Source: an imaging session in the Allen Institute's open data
# Moving stripes make a visual cortex ring at 5 Hz when the mouse stops running

This mouse ran through most of an hour of drifting stripes. When it settled into stillness, the same stripes usually did something different to its primary visual cortex. Activity collapsed, rebounded and collapsed again, about five times a second, in most neurons at every depth. Stillness alone rarely produced this rhythm. It took stillness and a visible pattern together.

Two other things stand out. Even during running, a grating hardly raised the cortex's total activity; mostly it changed which cells were active. And the cells that prefer very fast motion were most common in a thin band, 200 to 240 µm down. On average, that band was also the first to peak during the rhythm.

## The circuit and the experiment

Primary visual cortex (V1) receives the eye's signals through the thalamus, mainly in layer 4 and the deep part of layer 2/3. Excitatory cells pass them upward and sideways, and several kinds of inhibitory cell limit the spread. Layer 1, at the surface, holds only scattered neurons, nearly all inhibitory.

This five-month-old male expressed the fast calcium indicator jGCaMP8s in neurons generally, anchored in their cell bodies. Excitatory and inhibitory cells were therefore recorded together and cannot be told apart. Eight two-photon imaging planes, from 44 to 319 µm deep in a column 400 µm wide, held 2,781 neurons after a few possible duplicates were removed. Each cell was sampled 10.7 times a second. The planes were scanned in staggered pairs, so the population as a whole was sampled 43 times a second. Activity is given as percent change in fluorescence (ΔF/F), an indirect measure of firing; zero marks a cell's baseline and need not mean silence.

The mouse was head-fixed on a running disc and had no task. Gratings of broad stripes, one cycle per 25°, drifted in one of eight directions for two seconds, with one second of grey between them. Two blocks varied contrast from 5 to 80% at a drift rate of 1 Hz. Two others varied drift rate from 1 to 15 Hz at 80% contrast. Of 1,120 trials, 27 were blank, and a six-minute grey pause divided the session. The logged stimulus times ran one second behind the neurons' responses in every block. All times here allow for that, so delays from the stimulus are approximate.

The mouse ran on 912 trials, typically at 41 cm/s, and was still on 150. Outside the first finding, numbers refer to running trials unless stillness or the rhythm is named.

## 1. Stillness and a grating together start a rhythm

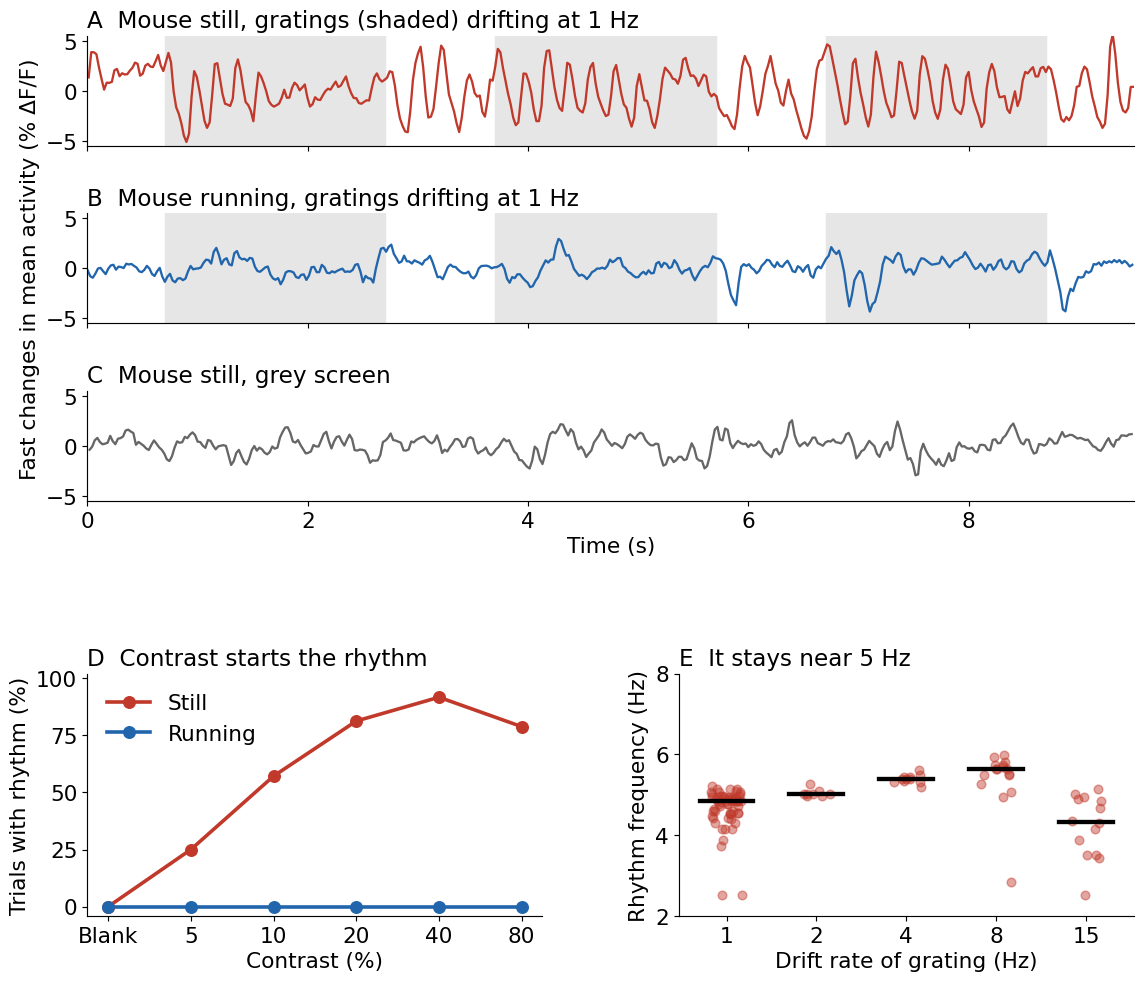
The rhythm appeared on 109 of the 144 grating trials in which the mouse was still, or 76%; the top trace shows a strong stretch. A trial counts as rhythmic when its fluctuation near 5 Hz exceeded that of 99% of running trials. Only 3 of 62 equally long still periods in the grey pause met that standard, and none of six still blank trials did. The nine running trials that met it all had gratings drifting at 4 Hz, which the cells can simply follow.

The rhythm grew more likely with contrast, from 2 of 8 trials at 5% to 81% of trials at contrasts of 20% and above (panel D shows the 1 Hz gratings). It also grew more likely with rest, from 53% of trials within five seconds of running to 90% after twenty seconds. After a brief lift, mainly at 203 and 242 µm, it opened with a fall in activity, which reached bottom about 175 ms after the grating appeared. Peaks followed near 265 and 465 ms. The beats usually faded during the second second. They often started again when a slow grating vanished, but seldom after one drifting at 8 or 15 Hz.

The brain set the pace. The median frequency was 4.9 Hz, and the middle half of trials lay between 4.6 and 5.1 Hz. The stimulus could nudge it, from 4.8 Hz with the slowest drift to 5.6 Hz with 8 Hz drift, then down to 4.3 Hz with the fastest.

Fully 85% of neurons were locked to the beat, and none ran in opposite phase. Some of this could be glow from surrounding tissue, but 51% stayed locked with all of that glow subtracted. A tuned cell also beat 2.4 times more strongly for its preferred direction than for stripes at right angles, while the glow around it changed by only 9%. Neither stray light nor a shaking brain would follow each cell's own preference so strongly.

Similar rhythms are known from electrical recordings in mouse V1, where they reduce visual responses (Einstein and colleagues, 2017) and become more common with familiar stimuli (Gao, Lim and Chubykin, 2021). Those studies describe a looser link to the animal's state than appears here. Nestvogel and McCormick (2022) tied the rhythm to the loop between thalamus and cortex, although its origin is still debated. A plausible mechanism is that, at rest, a visual volley recruits inhibition, thalamic cells rebound from it in a burst, and the burst starts the next cycle. Running would keep those cells too depolarised to rebound. The thalamus was not recorded here.

## 2. Gratings mostly change which cells are active

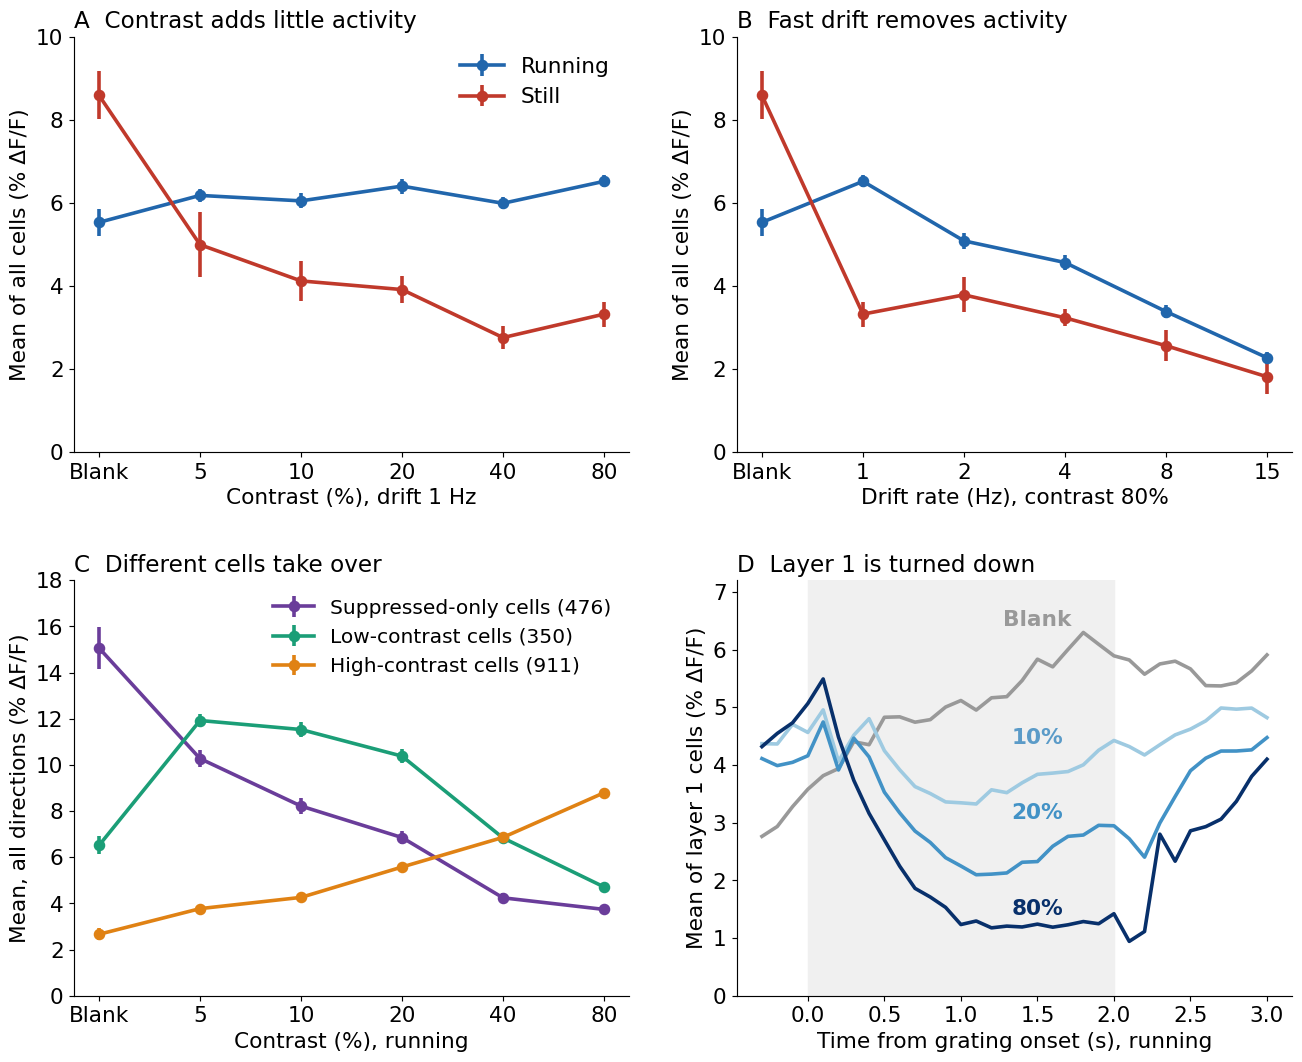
Some grating excited 72% of the neurons, judged on trials other than those that identified the favourite; a stricter test gives 59%. Yet the population mean barely moved. It was 5.5% ΔF/F on blank trials, 6.2% at the faintest contrast and 6.5% at a contrast sixteen times higher. Faster drift pushed it below the blank level, to 3.4% at 8 Hz and 2.3% at 15 Hz. The mouse ran about 7 cm/s faster during strong, slow gratings than during blanks, but allowing for speed left this pattern intact.

The mean stayed flat because gains and losses nearly cancelled. A strong, slow grating in any one direction excited about 21% of cells and suppressed about 15%. A 15 Hz grating excited 8% and suppressed 34%.

Three groups traded places as contrast rose. The first, 476 cells or 17% of the total, was suppressed by strong gratings and reliably excited by none. These cells averaged 15% ΔF/F on blank trials, 10% at the faintest contrast and under 4% at the highest. They were not merely rebounding between stimuli, because they held 12% during running in the long grey pause. A second group of 350 cells responded best at 20% contrast or less. Cells showing that preference in one block responded three to five times more to their faint grating than to the strong one in the other block. A third group of 911 cells grew with contrast in the textbook way.

A faint grating therefore evoked a partly different pattern of cells from a strong one. The patterns for 5% and 80% contrast correlated at 0.40, against 0.94 for two separate sets of 80% trials. Noise explains only part of the gap, since the faint pattern repeated itself at 0.75.

In the still mouse the balance tipped toward suppression. Strong, slow gratings held the mean at 3.3%, below both the long grey pause (4.6%) and the six still blank trials (8.6%).

The likely cause is inhibition that grows with the stimulus. Millman and colleagues (2020) found that somatostatin-expressing inhibitory cells in V1 prefer high contrast, whereas VIP-expressing inhibitory cells and many upper-layer excitatory cells prefer low contrast. Rising somatostatin inhibition would silence the first two groups here and leave only well-driven cells active. This session shows the exchange but cannot name the cell types.

## 3. Strong patterns turn down the most active cells of layer 1

The 60 neurons at 44 µm were sparse, as expected in layer 1, and are presumably mostly inhibitory. Strong gratings, taking all drift rates together, suppressed 32 of them, or 53%, compared with 26% of deeper cells. For 1 Hz gratings alone the shares were 43% and 17%. The layer's mean activity fell from 5.3% ΔF/F on blank trials to 2.8% at 20% contrast and 1.7% at 80% (panel D above). At a drift rate of 4 Hz it fell to about zero. Only 19 cells were excited by any grating, and 12 of those preferred low contrast.

A few cells carried most of this fall. The ten most active on blank trials dropped from about 22% to 3% ΔF/F under a strong, slow grating. They supplied nine-tenths of the change in the mean, and one alone supplied a third. The median for the layer went only from 1.9% to 1.0%.

A strong grating gave the layer a brief lift at onset, then roughly halved its mean activity within half a second. Activity largely recovered over the following second of grey. The suppression also occurred in the still mouse, and it survived full subtraction of the surrounding glow.

Auditory cortex offers a close parallel. There, a major class of layer 1 inhibitory cell responds less as sounds get louder, and blocking the output of somatostatin cells reverses that trend (Abs and colleagues, 2018). If V1 uses the same wiring, the upper dendrites of excitatory cells are inhibited by layer 1 when the scene is faint and by somatostatin cells when it is strong. That handover is a guess.

## 4. A thin band favours fast motion and leads the rhythm

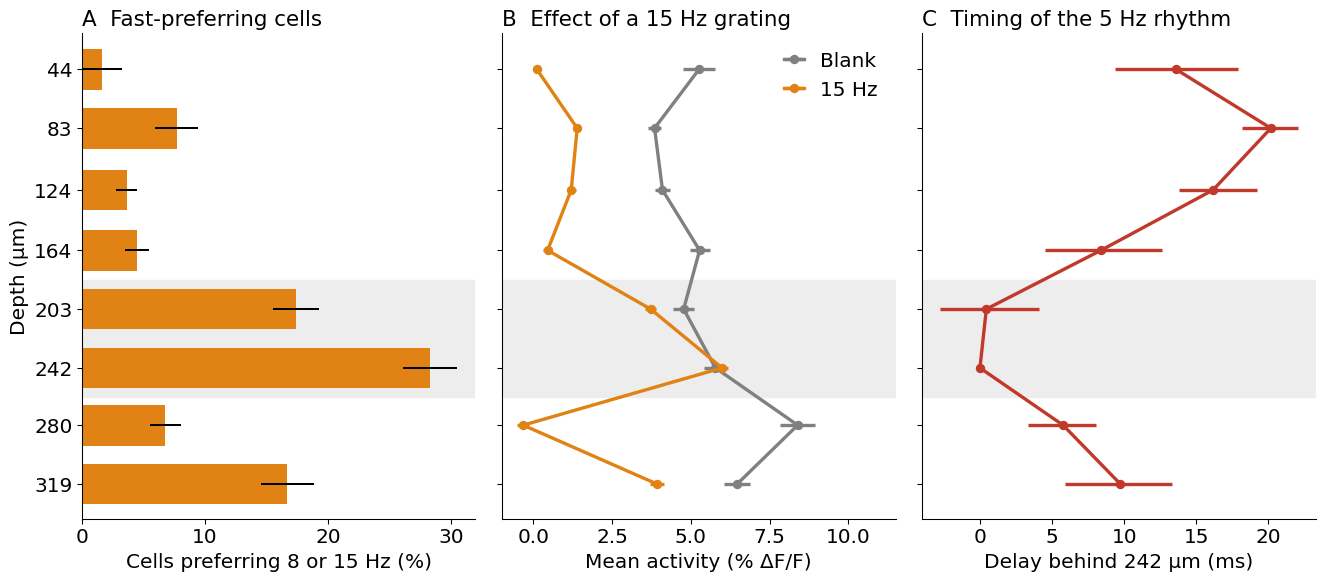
Preference for fast drift rose and fell sharply with depth. Cells preferring 8 or 15 Hz made up about 4% of neurons at 124 and 164 µm, 17% at 203 µm and 28% at 242 µm. Just 38 µm deeper, their share dropped to 7%. It rose again to 17% at 319 µm.

Neighbouring planes thus treated the same stimulus very differently. At 280 µm, a 15 Hz grating suppressed 79% of cells and took mean activity from 8.4% ΔF/F to about zero. At 242 µm the mean did not fall. The band did not escape suppression, which affected 52% of its cells in that plane, but its fast cells made up the loss. Fifty cells at 242 µm reported the direction of a 15 Hz grating correctly on 98% of trials. Fifty at 280 µm managed 72%, and fifty at 124 µm only 40%. For slow gratings, all three planes scored 94% or better.

The step between 242 and 280 µm appeared in both drift-rate blocks, in all four quarters of the field, in bright and dim cells, and in uncorrected fluorescence. Fading image quality with depth could not produce a profile that falls and then rises again.

The same band led the 5 Hz rhythm. On average, cells at 203 and 242 µm peaked first. Cells at 164 µm followed by 8 ms, at 124 µm by 16 ms and at 83 µm by 20 ms, while layer 1 lagged by about 14 ms. The two planes below the band lagged by 6 and 10 ms. Scanning order does not explain this, because 124 and 242 µm were scanned at the same instant. The lead was not peculiar to rest, since much the same order appeared in the running mouse when a slow grating vanished. Differences in the speed of the cells' calcium signals could contribute.

One guess covers both results: the band receives direct input from fast thalamic cells, which deliver rapid motion during running and rhythmic volleys during rest. It may lie near the border of layers 3 and 4, but no marker identified the layers. The rhythm's lead also extends to a plane with only a moderate share of fast cells, while the similar share at 319 µm comes with a lag. The match is therefore imperfect.

## 5. Slow and fast gratings end in opposite ways

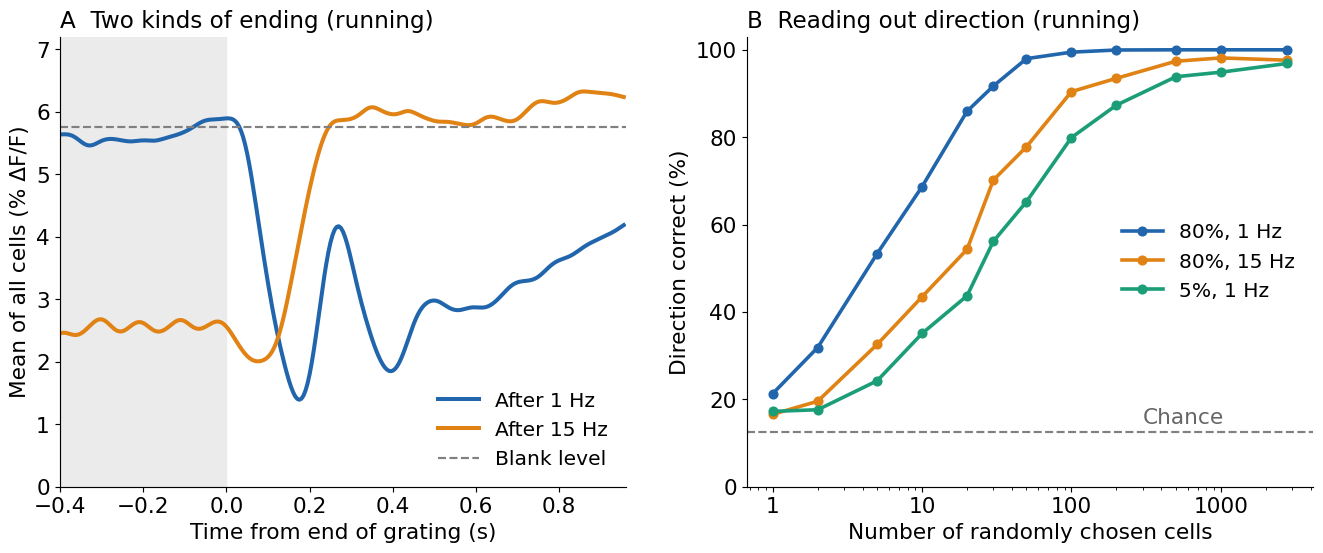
When a strong 1 Hz grating vanished, the population fell far below its blank level. Mean activity dropped from 5.6% to 1.4% ΔF/F in 175 ms, bounced at 270 ms and dipped again near 400 ms. The first drop occurred on 95% of trials. For most of the next second, a quarter to a third of cells stayed clearly below their blank level. Only 0.6% gave an off response, meaning activity above both the grating and blank levels.

The two troughs were about 220 ms apart, close to one period of the rhythm seen at rest. The running cortex may contain the same oscillator, damped so heavily that it dies after a cycle or two.

The end of a 15 Hz grating released the population. Activity returned to the blank level in about a quarter of a second, and 256 cells, or 9%, overshot it. Of the cells showing an overshoot in the first drift-rate block, 97% leaned the same way in the second. The share of cells with off responses grew steadily with drift rate, through 1.4% at 2 Hz and 3.7% at 8 Hz.

Probably a slow grating builds up both excitation and inhibition, and the inhibition outlasts the drive. A fast grating may give most cells little drive, so that they emerge unadapted and rebound.

Block changes added little of their own. Mean activity fell on entering each drift-rate block, as its faster gratings would predict. The one stimulus common to both kinds of block evoked nearly the same mean in each, 6.5% and 6.7% ΔF/F. Its responses did not fade over the hour.

## 6. A few dozen cells report direction, and the rhythm does not erase it

Twenty randomly chosen neurons identified the direction of a strong, slow grating on 86% of held-out trials, where chance is 12.5% (panel B above). Fifty reached 98%. At 5% contrast, 200 cells reached 87% and the whole population 97%. Even the faintest grating was thus represented almost without error.

Stopping cut a tuned cell's activity during its favourite grating by more than half, from 34% to 15% ΔF/F. The drop affected 90% of the 1,305 cells that could be compared with running trials less than a minute away.

Direction survived that loss surprisingly well. A readout of all cells, learned only from running trials, was right on 98 of 99 rhythmic trials with contrast of at least 20%. With 100 cells it scored 81% on those trials, against 94% during running. The rhythm itself does not appear to be the cause, since the 23 still trials without it scored 73%. When the readout learned from equal numbers of trials within each state, 100 cells gave 84% at rest and 86% during running.

Rest therefore shrinks and somewhat reshapes the responses while keeping most of their information about direction. One possible reason is that the rhythm acts as a shared gate. It would set when cells may fire, while each cell's tuned input still sets how strongly. The result holds for activity averaged over most of a grating; brief events falling in a trough might be lost.

## 7. Almost no recorded cell ignores the screen

Only 310 neurons, 11%, were neither clearly excited nor clearly suppressed, although a stricter test leaves about a fifth. Most of these still varied a little from one grating to another. Just 42 cells, 1.5% of the total, showed no detectable dependence on the stimulus, and 30 of them lay in the two shallowest planes. They were dimmer and had weaker signals than the rest, so some may simply have been hard to measure. With all surrounding glow subtracted, the share was still only about 2%.

The weakly visual cells leaned toward rest during the grating blocks. Counting each grating and the grey after it, 40% of the 310 were more active when the mouse was still and 19% when it ran. Across all neurons the split was even, at 26% and 25%. In the long grey pause, however, they favoured rest no more often than other cells, about 30% in each case. Their lean probably reflects a lack of the visual responses that running boosts.

Nor were they a special channel for behaviour. Fifty of them distinguished running from stillness with 93% accuracy, and fifty cells picked from the whole population reached 92%. The animal's state appears to be spread across the circuit, as expected if it arrives through diffuse modulatory inputs and through the thalamus. Changes in brain position and blood flow during running could add to this signal.

## How far this goes

These findings come from one column in one mouse on one day. The still trials came mostly from a handful of rests, and excitation and suppression were judged against only 21 running blank trials. Without a record of the pupil or eyes, stillness cannot be separated from lowered arousal, and eye movements remain untested. The mouse's earlier experience of gratings is unknown here, so familiarity may have strengthened the rhythm. The narrow fast band most needs repeating, in an animal whose layers and cell types have been identified.

